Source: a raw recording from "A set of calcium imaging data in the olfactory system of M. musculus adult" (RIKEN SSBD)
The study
The authors use in vivo two-photon GCaMP imaging of olfactory sensory neurons, their axon terminals in glomeruli, and mitral/tufted cells in adult mice, comparing activity during nasal airflow and during odors at several dilutions.

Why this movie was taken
It is one of many odor recordings, mostly narrow strips scanned at about 28 Hz to follow single sniff cycles. The mouse is tracheotomized, with artificial sniffing, one cycle per 0.6 s (inferred). GCaMP3 reports calcium in mitral/tufted cells, probably dendrites in glomeruli (inferred). The odor is valeraldehyde 1:100 (inferred from a file label) for 12 s; onset near 55 s is inferred, not recorded. Both panels show the same 489 x 24 µm strip. Top: fluorescence (gray). Bottom: dF/F against the 48-53 s mean: black no change, red +30%, yellow +80%, white +150% or more, blue -25%, cyan -50%. There are 255 frames, 0.110 s apart, each a mean of 3 scans, covering 48.0-75.9 s of an 81 s recording. The bottom panel is blurred by 4 µm, with detector offset not subtracted; motion and bleaching are uncorrected. No structures are labelled.

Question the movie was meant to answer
Does mitral/tufted cell calcium change along this strip around the odor exposure, and if so where, when and in which direction?

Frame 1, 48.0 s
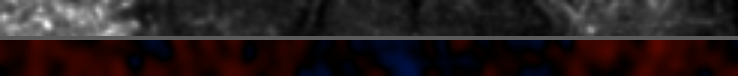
The strip probably crosses several glomeruli of the olfactory bulb, the neuropil balls where axons of sensory neurons sharing one odorant receptor excite the apical tufts of mitral and tufted cells. Odor drives glutamate release onto these tufts, and calcium enters through receptors and voltage-gated channels. Periglomerular and short-axon cells oppose this, so in other work mitral/tufted cells are either excited or suppressed by odor. Airflow alone can also drive sensory neurons mechanically, so the artificial sniffs may keep a rhythmic input going without odor. Valeraldehyde, an aliphatic aldehyde, will test which glomeruli gain calcium and which lose it.

At present, before the inferred odor onset, the cells are at rest or following airflow. GCaMP3 is brightest in a dense, mottled neuropil at one end, probably a packed dendritic tuft; the other end holds a moderately bright patch with fine processes, and dim territories divided by dark gaps lie between. Brightness here mixes sensor expression, dendrite density and resting calcium, so it does not rank activity. The two brighter ends sit slightly above the baseline mean and a small middle patch slightly below. These weak deviations could be sniff-phase or spontaneous activity, noise or early bleaching; one frame cannot separate them.

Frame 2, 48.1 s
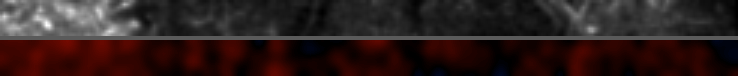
The mitral/tufted dendrites show a slight, strip-wide rise in GCaMP3 signal, still well before the inferred odor onset. The dense tuft at one end and the fine-process patch at the other stay weakly above the baseline mean. Several of the dim territories between them now join in, and the middle patch that was below the mean has come back to or just above it. That earlier dip was therefore brief and gives no evidence of lasting inhibition.

A change this small, shared by separate territories within 0.11 s, about a fifth of the inferred sniff cycle, could be airflow-driven input reaching many glomeruli together. Slight tissue movement in depth or noise in the dim regions could look the same, and the neuropil pattern itself is essentially unchanged. Only a rise and fall repeating about every 0.6 s would favor sniff-locked calcium entry, though breathing-like movement could share that rhythm.

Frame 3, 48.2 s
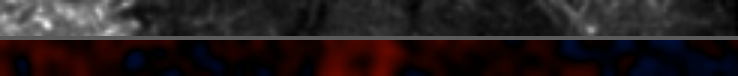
The mitral/tufted dendrites no longer change together. One dim territory near the middle, between two dark gaps, rises further to about 8% above its baseline mean, at most 12%, while the dense tuft falls back toward baseline and the fine-process patch at the other end slips slightly below it. The raised stretch is about 50 µm wide and roughly fills the space between the gaps, as expected if the tufts of one small glomerulus share input from the same class of sensory neurons.

Before the inferred odor onset, the likeliest drive would be airflow or spontaneous input, with glomeruli differing in strength or sniff phase. The middle glomerulus peaks one frame after the dense tuft, so one input reaching the glomeruli with different delays remains possible. The drop in the fine-process patch need not be inhibition, since decay of calcium or a small focal shift would look similar. In such a dim territory, few photons can also inflate dF/F, so the rise needs to recur at the sniff interval to count as a response.

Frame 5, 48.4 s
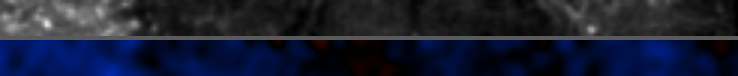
The mitral/tufted dendrites now lose GCaMP3 signal along most of the strip. The fine-process patch, already slipping, drops first, to perhaps 10-15% below its mean; the dense tuft, weakly above baseline at 48.2 s, follows and is similarly low by 48.4 s. The small middle glomerulus also falls, but from a higher level, and ends close to its mean.

A rise near 48.1 s and a fall within 0.3 s would suit half of a 0.6 s sniff cycle, with calcium being cleared between airflow-driven inputs. Because the baseline averages over sniffs, a trough below it need not be synaptic inhibition. The decline in the bright tuft is hard to blame on photon noise. Yet GCaMP3 usually decays over several hundred milliseconds, so such a rapid, shared loss could also be a small focal shift; the landmarks stay in place laterally, which does not exclude movement in depth. Recovery over the next few frames would support a cycle, though not its cause.

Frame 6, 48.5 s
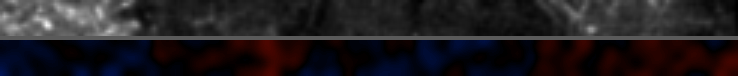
The mitral/tufted dendrites regain GCaMP3 signal over most of the strip, so the trough at 48.4 s was brief and not lasting inhibition. The fine-process patch, first to drop, swings furthest, from about 10-15% below its mean to slightly above it. The dense tuft climbs only to just under baseline. The dim territory beside it, low a moment ago, is now the most raised, while the small middle glomerulus slips to about its mean or just below.

This recovery fits renewed calcium entry with the next airflow pulse, and the fine-process patch leading the dense tuft in both fall and recovery could reflect different sniff phases. That order is hard to explain by one uniform movement in depth. Still, the fine processes also look a little crisper, so refocusing may contribute. One swing cannot establish a 0.6 s rhythm, and the middle glomerulus's earlier rise has not yet recurred.

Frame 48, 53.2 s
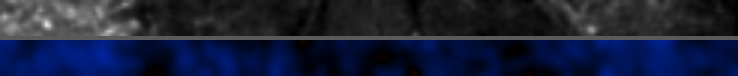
The mitral/tufted dendrites are still cycling around their pre-odor state, so the low GCaMP3 signal along most of the strip at 53.2 s is a trough and not a new inhibition. The dense tuft and the fine-process patch were similarly low about 0.6 s earlier, rose slightly above their means, then fell again. This recurrence, every 0.60 s, supports the sniff-locked rhythm that one swing could not establish.

The fine-process patch again recovers and declines before the dense tuft, by roughly 50 ms. The small middle glomerulus swings as well, about 4% either way and roughly 60 ms behind the dense tuft, so its rise at 48.2 s was a late sniff phase of a weak rhythm. Repeatable lags suggest that glomeruli receive airflow-driven input, or its feedback inhibition, at different sniff phases.

The landmarks keep their places, to about 0.1 µm, but rhythmic movement in depth could still contribute, especially as GCaMP3 usually decays more slowly than this. The dense tuft and middle glomerulus have also sagged by about 5% in 5 s, probably through bleaching or slow drift. This cycling is the background any odor response must exceed.

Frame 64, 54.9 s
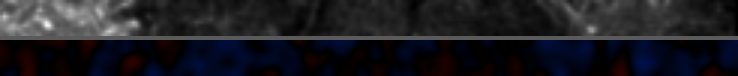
The mitral/tufted dendrites are still in their pre-odor cycle and show no odor response. At 54.9 s, just before inferred onset, most are slipping back from a peak toward or slightly below their means, within the swing seen before.

The latest upswing is staggered. From a shared trough, the fine-process patch and the dim territory beside the dense tuft regain GCaMP3 signal first, at 54.6 s. The dense tuft exceeds its mean at 54.7 s, while the small middle glomerulus is still low at 54.6 s and only regains its mean near 54.8 s, again the last to recover.

Such lags probably reflect differing airflow input or local inhibition across glomeruli; uneven, tilting tissue movement remains possible. An odor effect should raise the peaks, deepen the troughs or shift this order.

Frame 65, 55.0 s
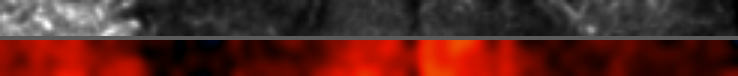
The mitral/tufted dendrites now depart from their pre-odor cycle, probably with the first odor-driven excitation. Within one 0.11 s frame, GCaMP3 rises to about 35% above baseline in the gap-side part of the dim territory between the middle glomerulus and the fine-process patch, and to about 20% farther from the gap. The small middle glomerulus gains about 26% and the dense tuft about 20%. The fine-process patch rises only about 7%, and the territory beside the dense tuft stays near baseline.

This exceeds the earlier swings and breaks their order: most dendrites had just begun falling, and two usual leaders now respond least. Probably glutamate from odor-activated sensory neurons is driving calcium entry into selected tufts, with amplitude set by each glomerulus's receptor. The strongest rise starts sharply at the dark gap while landmarks hold their places, which argues against uniform movement. A pressure pulse from odor switching could still excite airflow-sensitive neurons; persistence over later sniffs would favor valeraldehyde. No suppression is evident yet.

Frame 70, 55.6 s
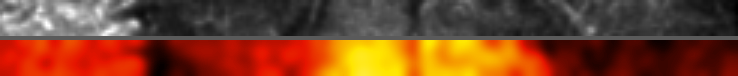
The odor-driven excitation, as it now appears, grows through one sniff and only partly decays before the next. The small middle glomerulus overtakes its neighbor: they reach about 90% and 80% above baseline at 55.3-55.4 s, against about 45% in the dense tuft. The territory beside the dense tuft was late rather than unresponsive, climbing to about 20-40% by 55.3 s. A thin process in the dark border between that territory and the middle glomerulus also roughly doubles in signal.

Calcium entry stays confined by sharp borders, including the dark gap between the two strongest tufts and a slanted edge toward the fine-process patch. This fits receptor-specific glomerular input and argues against tissue movement. Weaker input, or excitation delayed by local inhibition, could explain the late territory.

By 55.5 s all responders decline, the dense tuft by about a third, and at 55.6 s the strongest pair is still near 70-80%, probably because calcium clearance and GCaMP3 decay outlast the sniff. The neighbor's hint of renewed rise needs confirmation. The fine-process patch is raised by nearly 10% and its trough at 55.5 s stays at or just above baseline, shallower than before odor, so it gains weak excitation, or scattered light from its neighbors, and no suppression.

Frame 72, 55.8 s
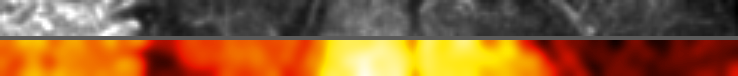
The odor-driven excitation is renewed about one inferred sniff after it began, and it builds on calcium left from the first. By 55.8 s, GCaMP3 in the small middle glomerulus reaches roughly 100-135% above baseline, the gap side of its neighbor about 85-105%, with less farther out, and the dense tuft about 55%, all at or above their first-sniff peaks. In the middle glomerulus, the new gain is smaller than the first but starts from nearly 80%, so summation of calcium and slow sensor decay probably explain much of the higher peak. Recurrence weakens the idea of a single pressure pulse from odor switching.

Most of the rise comes by 55.7 s in every responder, including the territory beside the dense tuft, which reaches about 25% on the dense-tuft side and 46% toward the middle glomerulus. Its clear delay on the first sniff has therefore almost vanished, as if a slow build-up of weak input or an early inhibition held it back only once. The fine-process patch peaks at about 10-15%, above its pre-odor peaks, and starts falling at 55.8 s, early as before; no suppression below baseline is evident.

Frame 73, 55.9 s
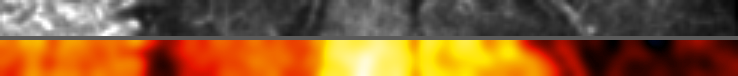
The odor-excited mitral/tufted dendrites have passed the top of their second sniff response, and they leave it at different rates. The middle glomerulus holds at about 115% above baseline. The gap-side part of its strong neighbor falls fastest, from about 94% to 80%, while the part toward the slanted border hardly moves from about 70%. The dense tuft eases from about 55% to 50%. Where the signal holds, calcium entry has probably slowed to about match clearance, with GCaMP3's slow decay helping; the neighbor's gap-side tufts may receive a briefer input or clear calcium sooner. The territory beside the dense tuft has also stopped climbing.

The fine-process patch falls from about 12% to 8% above its mean, with one tiny spot just below. Its processes stay in place laterally, so sideways movement is unlikely, though a focal change is not excluded. This continues its early sniff-phase decline; local inhibition could contribute, but the patch is still above baseline and gives no evidence of odor suppression.

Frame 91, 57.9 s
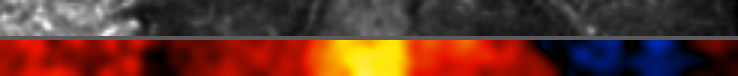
The odor-excited mitral/tufted dendrites have settled into a sustained, sniff-modulated response, but one glomerulus is fading. The current frame is a trough, so its lower signal overall is mostly cycle phase. At the latest peak, about 57.6-57.7 s, the middle glomerulus again reaches about 110% and the dense tuft about 50%, close to their second-sniff peaks. Its strong neighbor has lost some 30 points along most of its width: the gap side now peaks near 64% instead of 94%, and the part toward the slanted border near 43% instead of 71%.

Such selective loss argues against bleaching or a weaker odor pulse. It probably reflects receptor adaptation in that glomerulus's sensory neurons, or growing presynaptic or lateral inhibition. The loss is proportionally somewhat larger away from the gap, a weak hint of differing tufts or two glomeruli. Between sniffs the middle glomerulus stays near 75-80%, so its calcium never clears.

The fine-process patch has lost its weak early rise and cycles again from slightly above its mean to about 10% below. Those troughs match pre-odor ones, so odor suppression remains unproven.

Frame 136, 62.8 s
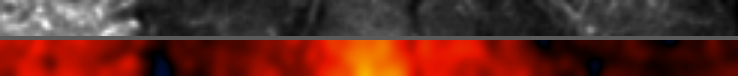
The odor-excited mitral/tufted dendrites still follow each sniff, but adaptation has now spread to every responder. The middle glomerulus peaks near 75%, down from about 115%, and falls to about 50% between sniffs instead of 75-80%. Its sniff-locked gain has shrunk little, from roughly 35 to 30 points, so most of the loss lies in the sustained calcium. Sensory-neuron adaptation or growing presynaptic inhibition could explain this; in other work, glutamate release onto these dendrites itself adapts more strongly at higher odor concentration [PMC8059884].

The dense tuft peaks near 40%, down from about 55%, and drops to about 12% between sniffs. The neighbor's gap side has held peaks near 48% since about 59 s and its far part near 30%, so its early fading has stopped. The territory beside the dense tuft has weakened to about 26% toward the middle glomerulus and 14% on the dense-tuft side. These different time courses argue against bleaching or a general loss of odor as the main cause.

The fine-process patch still falls and recovers first, with troughs about 10% below baseline. Its timing and depth remain pre-odor-like, giving no evidence of odor suppression.

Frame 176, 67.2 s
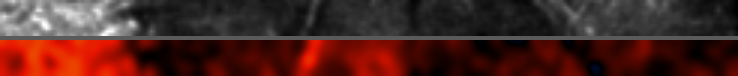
The middle glomerulus and its strong neighbor have probably lost their odor drive, close to the inferred end of the 12 s exposure. Adaptation had slowed: at 66.7 s they still peaked near 70% and, on the gap side, 45%. They then fell as in any trough, but when the dense tuft and fine-process patch recovered at 67.1 s, this pair kept falling, to about 18% and 5% at 67.2 s. The missing upswing marks the change; calcium clearance and GCaMP3 decay shape the fall.

The dense tuft still climbs to about 30%, a little below its last odor peak but well above pre-odor peaks. Airflow alone may not explain this, so residual odor acting on more sensitive receptors, or excitability outlasting the odor, is possible. The thin process along the middle glomerulus's border also rises with this sniff. It had been raised and sniff-modulated throughout the odor and now stands out as its surroundings fade, so it most likely carries calcium and belongs to a different unit than the middle glomerulus.

The fine-process patch dips to about 10% below baseline, as on earlier sniffs, and recovers within 0.2 s; suppression remains unsupported.

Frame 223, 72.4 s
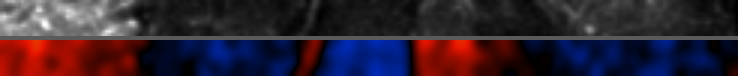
The odor-excited glomeruli have split after the inferred odor end, some rebounding and one falling silent. The neighbor's gap side dipped about 5% below its mean at 67.7 s, then rebuilt its response sniff by sniff to peaks near 40% by 69 s, and now swings from about 20% to 45%. The dense tuft sagged to about 4% at 67.6 s, then climbed to peaks near 50%, above its late-odor 36%. The middle glomerulus passed below its pre-odor mean at 67.7 s and has stayed about 8-15% under it since 69 s, the first sustained loss here.

Their sharp border at the dark gap argues against bleaching or general movement. Residual odor may excite the rebounding units, as incomplete odor clearance was thought to do elsewhere [PMC6597857]; weakening odor could also relieve adaptation or inhibition. Exhausted sensory neurons or lingering inhibition may hold the middle glomerulus down. The neighbor's far part swings only from about 6% to 16%, again suggesting differing tufts or two glomeruli.

The border process stays strongly raised and follows each sniff. The territory beside the dense tuft and the fine-process patch cycle near baseline, without sustained suppression.

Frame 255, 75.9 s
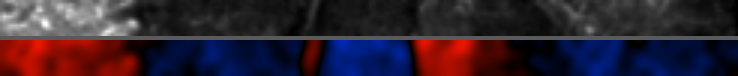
The odor-excited glomeruli are returning toward rest at different rates, while the middle glomerulus stays depressed. Over the latest sniff its GCaMP3 signal remains about 9-15% below its mean, with only a faint upswing near 75.7 s, so its loss has outlasted many sniffs. The dense tuft and fine-process patch still rise with that sniff, which argues against bleaching. Exhausted sensory input, lingering inhibition or calcium-activated potassium current after strong firing could each explain it; during odors in other work, suppressed mitral/tufted calcium nearly always came with reduced glutamate input [PMC8059884], which favors the first.

The strong neighbor's gap side now cycles between about 12% and 35%, down from 20% and 45%, and the dense tuft peaks near 35%, down from about 47%. Both rebounds are subsiding together, as expected if residual odor or heightened excitability wanes. The territory beside the dense tuft and the fine-process patch cycle near baseline, the patch again recovering and declining first.

The border process is still far brighter than before odor and swings with the sniff. A sideways shift of at most about 2 µm cannot explain that, so it probably carries lasting, subsiding calcium.

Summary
Each glomerulus gathers sensory axons sharing one odorant receptor. Their glutamate drives calcium entry into mitral/tufted dendrites, while local interneurons restrain it. From 48.0 to 54.9 s, GCaMP3 cycled weakly every 0.60 s, up to about 10% around the mean, with the fine-process patch leading and the middle glomerulus lagging the dense tuft. This was probably airflow-driven, perhaps with some tissue movement.

At 55.0 s, selected tufts gained calcium within one frame. By 55.8 s, the middle glomerulus averaged about 117%, the gap side of its neighbor 94% and the dense tuft 55%, as sniff responses summed on incompletely cleared calcium. All then adapted at different rates: the neighbor within about 4 s to a plateau near 48%, the middle glomerulus gradually to about 70%, the dense tuft to about 36%.

Near 67.2 s, the middle glomerulus and neighbor missed an upswing. The middle glomerulus fell below its pre-odor mean at 67.7 s and stayed there. The neighbor's gap side and the dense tuft sagged, then rebounded by 69 s to peaks near 40% and 50%, subsiding to about 35% by 75.9 s. A thin process bordering the middle glomerulus stayed raised from odor onset to the end.

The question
Yes: calcium changes with place, time and direction. Odor timing is inferred, but three other recordings of this strip show the same onset within 0.6 s, adaptation, split after odor and border process. Increases begin at 55.0 s and dominate at 55.6-55.8 s in the middle glomerulus, its neighbor, the dense tuft, the border process and, later on the first sniff and more weakly, the territory beside the dense tuft. They persist, sniff-modulated, to about 67 s, matching the inferred 12 s exposure; the kymograph, at the middle glomerulus's edge, shows both limits. The fine-process patch rises only weakly, to about 10-15% on the first two sniffs; its later troughs, as at 57.9 s, resemble pre-odor ones. The only sustained decrease, about 8-15% in the middle glomerulus, follows odor (72.4 and 75.9 s).

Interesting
1. The most strongly excited glomerulus ends below its pre-odor level while the dense tuft and neighbor rebound, the dense tuft above its late-odor peaks. Exhausted sensory input, lingering inhibition or potassium current could lower the first; residual odor, relief from adaptation or released inhibition could raise the others. I am confident of the difference, unsure of the cause. In other work, suppressed mitral/tufted calcium during odor nearly always came with reduced glutamate, and presynaptic inhibition explained little of the input dynamics [PMC8059884]. Image glutamate or sensory-terminal calcium beside dendritic calcium, with measured odor clearance and a blank.

2. The strong neighbor fades early, dips after odor, then rebounds mainly beside the dark gap, about three times more than farther away. It may contain two glomeruli, or tufts with different adaptation and inhibition. I am fairly sure of the uneven rebound, less so of its anatomy. Volume imaging, single-cell labelling and several valeraldehyde dilutions could separate these.

3. The fine-process patch leads the dense tuft by about 50 ms before odor, 60-75 ms during it and nearly 100 ms after it. Airflow input or feedback inhibition may set each glomerulus's phase, and odor history may shift it. I am fairly sure of the lag, as it recurs in the other recordings, but movement in depth remains possible. Change sniff rate, stop nasal airflow while breathing continues, and image a calcium-insensitive marker at the full scan rate.

